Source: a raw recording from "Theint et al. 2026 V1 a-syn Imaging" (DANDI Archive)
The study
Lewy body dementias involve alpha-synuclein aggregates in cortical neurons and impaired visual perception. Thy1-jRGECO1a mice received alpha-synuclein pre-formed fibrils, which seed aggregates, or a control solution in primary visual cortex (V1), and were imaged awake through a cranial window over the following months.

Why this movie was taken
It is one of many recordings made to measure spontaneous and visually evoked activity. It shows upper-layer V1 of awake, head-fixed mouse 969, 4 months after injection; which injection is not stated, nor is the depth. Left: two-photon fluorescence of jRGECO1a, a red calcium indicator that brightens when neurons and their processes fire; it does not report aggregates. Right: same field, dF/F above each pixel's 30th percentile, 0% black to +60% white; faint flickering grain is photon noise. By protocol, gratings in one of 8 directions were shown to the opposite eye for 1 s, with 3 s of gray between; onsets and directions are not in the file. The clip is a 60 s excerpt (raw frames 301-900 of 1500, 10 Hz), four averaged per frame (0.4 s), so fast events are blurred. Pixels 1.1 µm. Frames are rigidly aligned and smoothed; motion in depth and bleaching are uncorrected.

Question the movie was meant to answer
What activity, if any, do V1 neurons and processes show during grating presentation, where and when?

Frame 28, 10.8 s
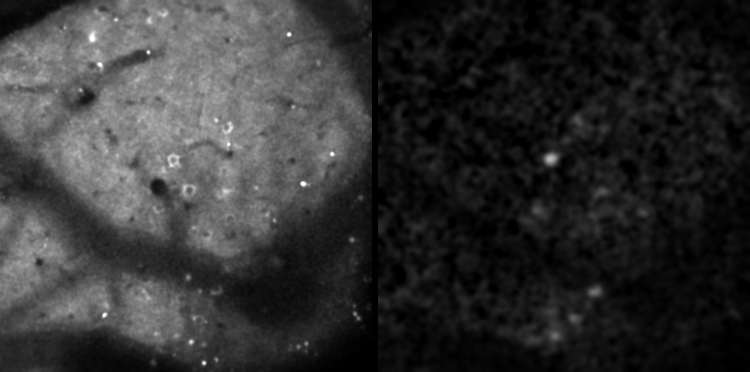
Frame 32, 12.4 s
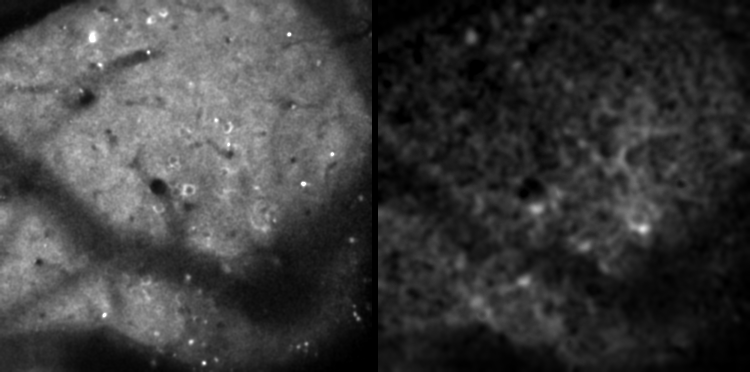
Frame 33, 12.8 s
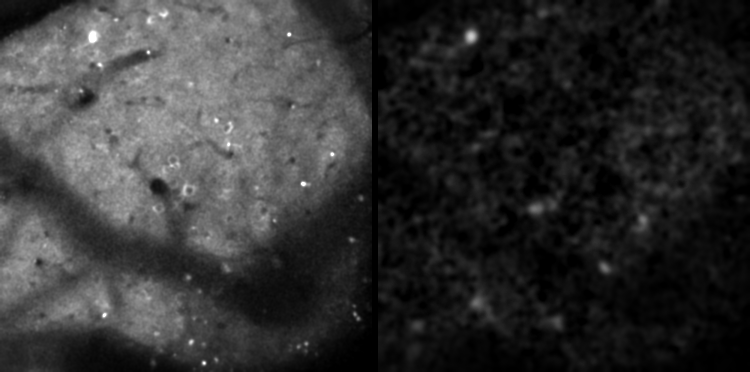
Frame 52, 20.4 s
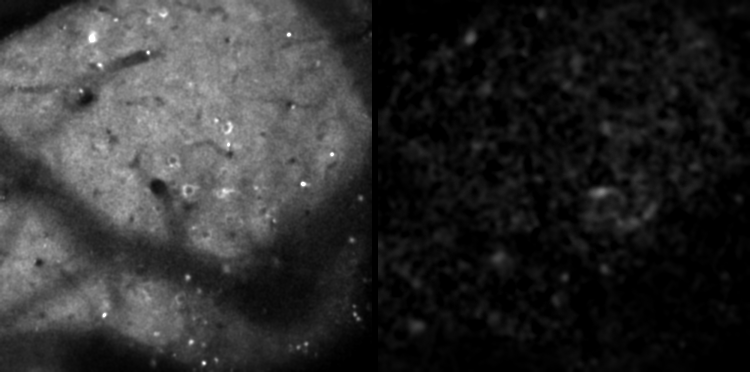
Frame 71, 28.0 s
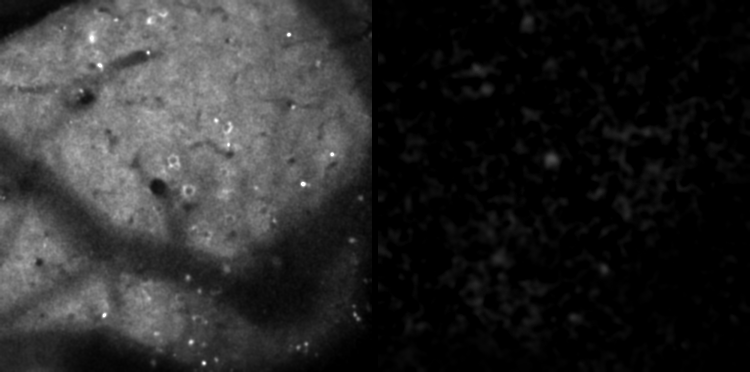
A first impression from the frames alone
Steady puncta and vessel-edge spots split into two groups that brighten in opposite halves of the 4 s cycle. Seen: the lower punctum by the elongated vessel and the spot on the far edge of the large vessel brighten mainly about 2-2.8 s into each 4 s of clip time (lower punctum 6.8, 30.4, 34.0, 42.4, 50.8, 54.4 s; far-edge spot 10.8, 18.4, 30.4, 42.4, 50.8, 54.4 s). The upper punctum and the near-edge spot brighten mainly at about 0-1.6 s (upper punctum 12.4-13.6, 40.8, 44.4, 45.6, 48.8-49.6 s; near-edge spot 0.8, 12.8, 16.8, 20.4, 28.0, 32.0, 40.8, 44.0-44.4, 48.8-49.2 s). There are exceptions, such as the near-edge spot at 3.2 and 59.2-59.6 s. The notes say some puncta share the rhythm, but not that there are two opposed groups. Known: lysosomal or lipofuscin signal should not follow spikes. Inference: opposite signs suggest the tissue oscillates in depth or tilts once per grating cycle, with some puncta above focus and others below. If so, the pair is a built-in focus meter for the whole recording. Alternatively, some spots are boutons or dendrites driven by onset and others by offset.

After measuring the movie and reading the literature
Opposite-phase spots are probably visual responses, not focus shifts
In one recording of mouse visual cortex, some bright spots light up early and others late in each 4-second stimulus cycle, and this looks more like nerve cells answering different moments of the stimulus than like tissue moving in and out of focus, although depth was never measured.

First, what cannot be tested: the data contain no z-stack and no stimulus times, so depth is not measured and no group can be called onset or offset.

The observation is partly right. Folding fluorescence on 4 s, the far-edge spot peaks at 2.4 s in 12 of 15 cycles (+35%) and the lower punctum is brighter late than early in 15 of 15. The early pair is weaker: the near-edge spot is early-dominant in 13 of 15 cycles (p=0.015), the partly saturated upper punctum in only 10 of 15 (p=0.08). Of 94 spots found automatically, 15 are locked both with and without surround subtraction: 7 early, 7 late, 1 between. Phases hold in split halves.

The split is not general. It recurs in one of three other grating movies and is absent from the same mouse's other grating field. Two dark movies have no locked spots (0/143, 0/147). A looser census showed two groups in all grating movies, but subtracting a responding surround manufactures antiphase in silent spots.

Calcium is the likeliest cause (about 80%). The far-edge 'spot' is a cell-sized ring. Process-like pixels picked on odd cycles brighten with it in 7 of 7 held-out even cycles; this is shown for one cell only. The lower punctum changes by 35% of its local contrast late versus early, two bright static dots by under 2% (partly saturated). Contrast of static structure changes by +0.4±0.2%, whereas injected blur of 0.6 px would give -1.8%. Blur only stands in for axial motion.

Evidence against is real. Contrast gain rises 1.3% at 3.2 s, and the upper punctum follows contrast gain (r=0.47 after removing the fold). Two of nine unsaturated margin dots lock, one of them itself in the late group. I first took positive cross-group residual correlations as refuting a seesaw. With ten spots and neuropil regressed out they average +0.06, 12 of 25 negative, and simulation shows that a steady seesaw would go unnoticed. A small focus component, or a focus effect on individual spots, is therefore not excluded.

The mechanism stays open: onset versus offset, rebound, or suppression and recovery. A later phase at the field margins hints at a spatial split, unverified.

Ryan et al. already describe opposite-sign ROI changes from z-motion in awake V1; Funayama et al. describe early and late V1 responses after grating flashes. The source paper was inaccessible. What remains is one ordinary-looking case of stimulus-locked signals at two phases, not a demonstrated focus meter.

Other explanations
1. Depth oscillation or tilt once per grating, about 10% as main cause. For: opposite signs; 1.3% contrast gain change at 3.2 s; absence in the dark is compatible; the seesaw test lacks power. Against: static dots nearly still, contrast metric that would see 0.6 px blur shows +0.4±0.2%, no vessel outlines in the fold by eye, one cell whose soma and processes brighten together. Needed: z-stack matching; not possible here.
2. Analysis artefact, about 5% as full account. Subtracting a locked surround makes silent spots look antiphase: 5 spots here and 16, 17 and 12 in the other grating movies fail agreement with raw fluorescence. Against: far, lower and (96,10) are late in raw fluorescence.
3. Selection of frames by a reader: not rejected for the upper punctum (p=0.08); rejected for far and lower (p<0.0005).
4. Stimulus-light leakage: unlikely (about 1%); it should give one phase across the field, including vessels (inference; not tested separately).
5. Vessel dilation or absorption: about 4% for the vessel-edge spots; not measured. Spots away from the large vessel show the same late phase, e.g. (147,190) at 2.4 s.

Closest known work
Nearest for the reader's idea: PMC7318612 (Ryan et al. 2020; passages opened). Same: in awake mouse V1, z-motion makes one ROI dim while another brightens, beads above and below focus change oppositely, and vessels give the depth reference. Differs: synaptic boutons, locomotion, measured z.

Nearest for our explanation: PMC4537103 (Funayama et al. 2015; passages opened). Same: a grating in awake mouse V1 evokes an early response and a late one persisting about 2 s. Differs: brief flashes, and preferential reactivation of the same population rather than two groups.

Also opened in passages: PMC6181368 (Thy1-jRGECO1a mice, V1 grating responses and lysosomal accumulation), PMC5519560 (V1 neuropil responses to gratings), PMC7092962 (V1 responsiveness by depth), PMC8643497 (cortical dysfunction after alpha-synuclein seeding; a check, nothing relevant in the passage). Not opened, search result only: PMC9072422 (ON/OFF domains in mouse V1).

Left as new: only the description of two phase groups (7 and 7 spots) in this recording.

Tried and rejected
Registration, contrast, blur and dark-vessel regressions, then a blur-injection control. Spot width versus brightness: uninformative, because background biases the width of dim spots. First census on surround-subtracted traces showed two groups in all four grating movies; largely a subtraction artefact in 3 of them, replaced by a check. Residual correlations among five spots looked clearly against a seesaw (-0.04 to +0.33 across groups), but the ten-spot version with simulation showed the test has little power, so that argument is withdrawn as decisive. Aligning movies by raw frame number to guess onset gave inconsistent phases. Checks (error) and 23 (no output) were rerun as 16 and 27.

Could processing have produced it? The dF/F panel's percentile baseline and clipping at zero could exaggerate it, but locking was measured in the left fluorescence panel. Four-frame averaging (0.4 s) limits timing and hides fast motion; it cannot create a 4 s rhythm. The 60 s excerpt gives only 15 cycles. Saturation affects the upper punctum and some static dots. Axial motion was never corrected.

